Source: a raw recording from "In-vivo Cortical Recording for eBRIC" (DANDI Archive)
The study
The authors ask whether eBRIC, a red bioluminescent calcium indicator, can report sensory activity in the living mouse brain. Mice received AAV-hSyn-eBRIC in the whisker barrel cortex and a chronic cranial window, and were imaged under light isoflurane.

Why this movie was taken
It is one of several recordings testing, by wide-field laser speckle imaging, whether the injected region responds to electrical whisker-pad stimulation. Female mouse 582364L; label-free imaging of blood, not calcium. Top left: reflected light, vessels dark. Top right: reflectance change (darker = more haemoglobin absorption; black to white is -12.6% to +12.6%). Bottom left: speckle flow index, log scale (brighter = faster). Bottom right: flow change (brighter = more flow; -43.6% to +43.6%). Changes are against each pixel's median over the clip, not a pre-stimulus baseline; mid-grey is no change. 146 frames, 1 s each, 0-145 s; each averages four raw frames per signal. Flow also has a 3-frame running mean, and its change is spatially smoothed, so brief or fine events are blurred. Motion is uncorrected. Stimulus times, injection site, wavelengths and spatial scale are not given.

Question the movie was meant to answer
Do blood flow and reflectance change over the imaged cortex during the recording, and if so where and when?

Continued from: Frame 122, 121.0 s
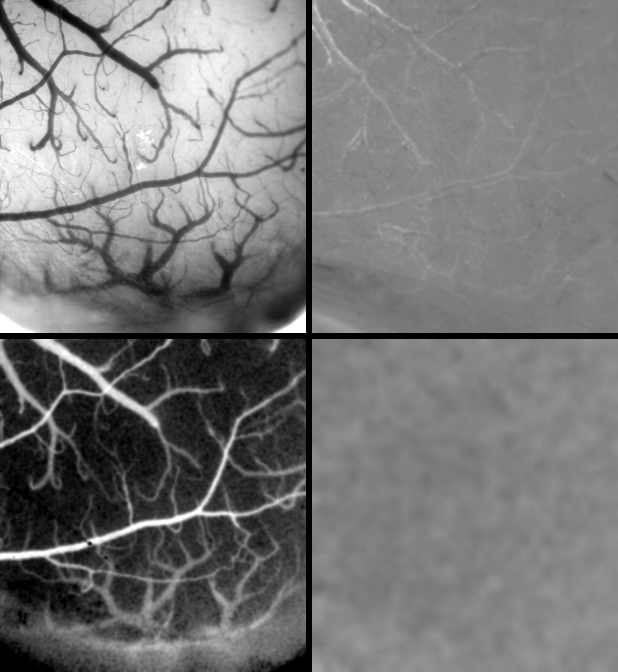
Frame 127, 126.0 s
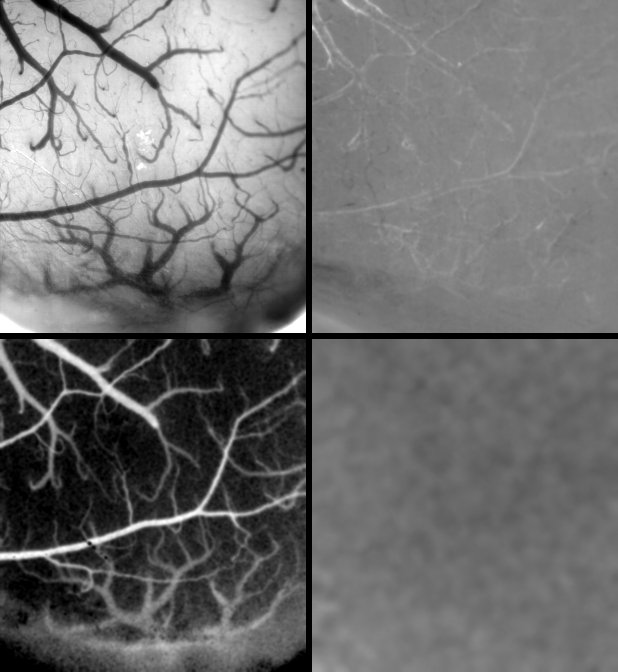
The cortex loses its recovered blood flow in another step, deeper on one side than the other. Flow is about 3% above its clip median at 122 s, begins falling at 123 s and is 6-7% below median by 125 s, then changes little at 126 s. The deficit is about 8% through the centre and right but only 1-5% on the left, so that side is partly spared. Tissue reflectance rises by less than 1% at 125 s and returns by 126 s, so any loss of blood volume is small and brief.

Downstream arterioles are probably regaining tone, more in one territory than its neighbour; a fall in blood pressure alone would be expected to act more evenly. The presumed artery and its ascending branch stay about 2% narrower than their medians. Their pale lines look clearer by 124-126 s, but no further narrowing accompanies the drop.

The long pale branch at the upper left fades while other vessels gain lines, so slight displacement or passing changes in filling affect individual branches. The parent vein stays about 2% narrower than its median, which still fits reduced filling. No barrel-sized focus appears.

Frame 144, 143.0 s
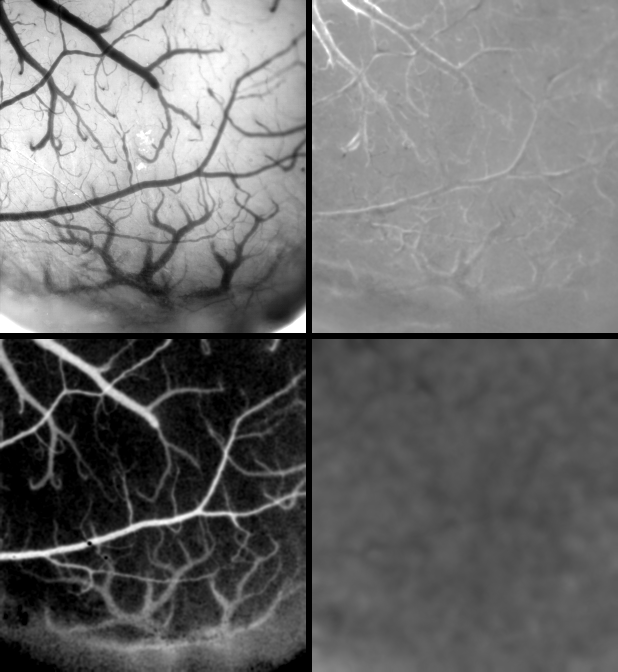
The cortex briefly restores its blood flow, then falls through a series of swings to the lowest perfusion in these notes, well below the low at 59 s. Flow is back near its clip median at 129-130 s, dips near 133 s, returns almost to median at 135 s, drops to about 11% below by 138 s, partly recovers at 140-141 s and is about 15% below across the window by 143 s. The drop to 137 s begins more strongly on the side of the upper-left vessels. Tissue reflectance is lowest near 131-132 s, about 2% above its median at 138 s and highest at 143 s, so blood volume probably falls with flow.

Arterioles are probably constricting together, with lower blood pressure a possible contributor. The recoveries come about 5-6 s apart, so smaller vessels or pressure are still fluctuating on top of the decline. The presumed artery narrows slightly further, to about 2.6% below its median width, and its pale lines strengthen by 143 s. The large upper-left vein pales along both margins and is about 3% narrower, so its reduced filling is measurable rather than a shift alone; the lower presumed veins pale too.

The cortex thus nears the clip's end opposite to its dilated start, without a barrel-sized focus.

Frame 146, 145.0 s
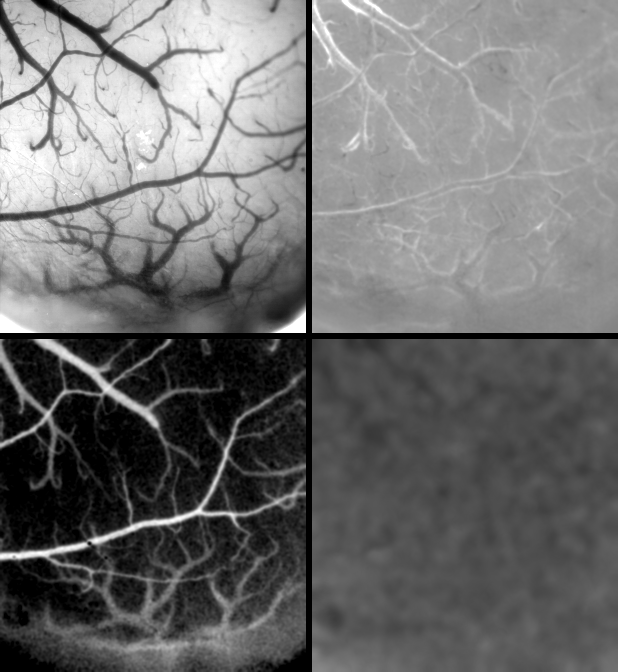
The cortex sinks further and ends the recording at its lowest flow and blood volume. Tissue flow reaches about 17% below its clip median at 144-145 s, and reflectance is about 3% above its median, its highest in the clip.

Surface vessels hold less blood too. The presumed artery is now about 4% narrower than its median, its ascending branch about 3% and the large upper-left vein about 4%, and paling along both margins of the artery's middle stretch fits narrowing rather than a simple shift. Paling also spreads into finer branches. Narrowing of arteries and a vein with falling flow suggests general constriction with less filling; lower blood pressure or a changing anaesthetic level could add to it.

Over the clip, the artery narrows almost continuously from about 15% above to 4% below its median width, and this slow change follows the slow fall in tissue flow. The repeated surges and dips ride on top without matching changes in the artery's width, so they probably arise in smaller vessels or from pressure. Most span the window, though several are stronger on the upper-left side, and none forms a clear barrel-sized focus. Without stimulus times, none can be assigned to whisker stimulation rather than vasomotion, arousal or systemic drift.

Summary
Arteriolar muscle sets resistance, so cortical flow depends on vessel tone and blood pressure; active neurons can relax that muscle locally. This movie shows blood, not neuronal activity. The cortex begins dilated: tissue flow is about 29% above its clip median, reflectance is 6% low, and the long mid-field vessel, probably an artery, is 15% wider than its median. Over 145 s that vessel narrows almost continuously, to 4% below median. A large upper-left vein narrows too, and flow falls with them. Flow peaks at +33% near 6 s, reaches its median by 26 s, is about 10% low at 59 s, hovers around or below median from 84 to 135 s, and ends at its lowest, about 17% below, with reflectance 3% high. Faster surges and dips recur every 5-14 s on top of this. The larger early ones come with matching filling and emptying of blood volume, but the artery's width does not follow them. A slow change in vascular tone, perhaps set by anaesthetic level or blood pressure, plus faster changes in smaller vessels or pressure, best explains this. Whole-image vessel shifts are too small to account for it.

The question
Yes: flow and reflectance both change, mostly across the whole imaged cortex. One pattern shared across the window carries about 92% of the fast flow variation. A smaller part is regional. The surge at 14 s is largely confined to tissue around and below the upper-left vessels; the surge at 43 s, and small rises at 65 and 95 s, are also stronger there, while that side is partly spared at 125 s. These areas are broad and run off the window, so they are not clear barrel-sized foci, though they are candidates for a local response. In a test with artificial responses after the first 30 s, a barrel-like bump of 10% would nearly always have been found but one of 5% usually missed. Evoked responses can be very small under isoflurane (PMC7317444), so a small one may be hidden. The movie answers where and when blood signals change, but without stimulus times or the injection site it cannot show whether whisker stimulation caused any of it.

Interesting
1. Artery width follows the slow fall in flow (r about 0.96) but not the fast surges. Slow tone and fast flow may be controlled at different levels, with pial vessels setting the first and smaller arterioles or pressure the second. Confidence is moderate, because artery identity is inferred and very small diameter changes would be missed. Higher-resolution diameter measurements with arterial pressure would test this.

2. Flow surges recur irregularly through the whole clip, with a median interval of 8 s and a spectral peak near 0.1 Hz, the range of spontaneous vasomotion (PMC11023696). Two other recordings of this mouse show similar irregular surges and an early high-flow period followed by decline, so both features recur. Uneven intervals make a fixed-rate stimulus less likely, but an irregular schedule, arousal or pressure could still cause them. Confidence in vasomotion is low to moderate. Recordings without stimulation, plus pressure and respiration, would help.

3. The same side of the cortex repeatedly surges more than the rest, in this and the two other recordings, with blood volume rising there too. It could be whisker cortex responding, spontaneous regional activity, or a separate arterial territory. Confidence that the emphasis is real is moderate to high; confidence in its cause is low. Stimulus timestamps aligned with these regional rises, and a map of the barrel field, would test it.

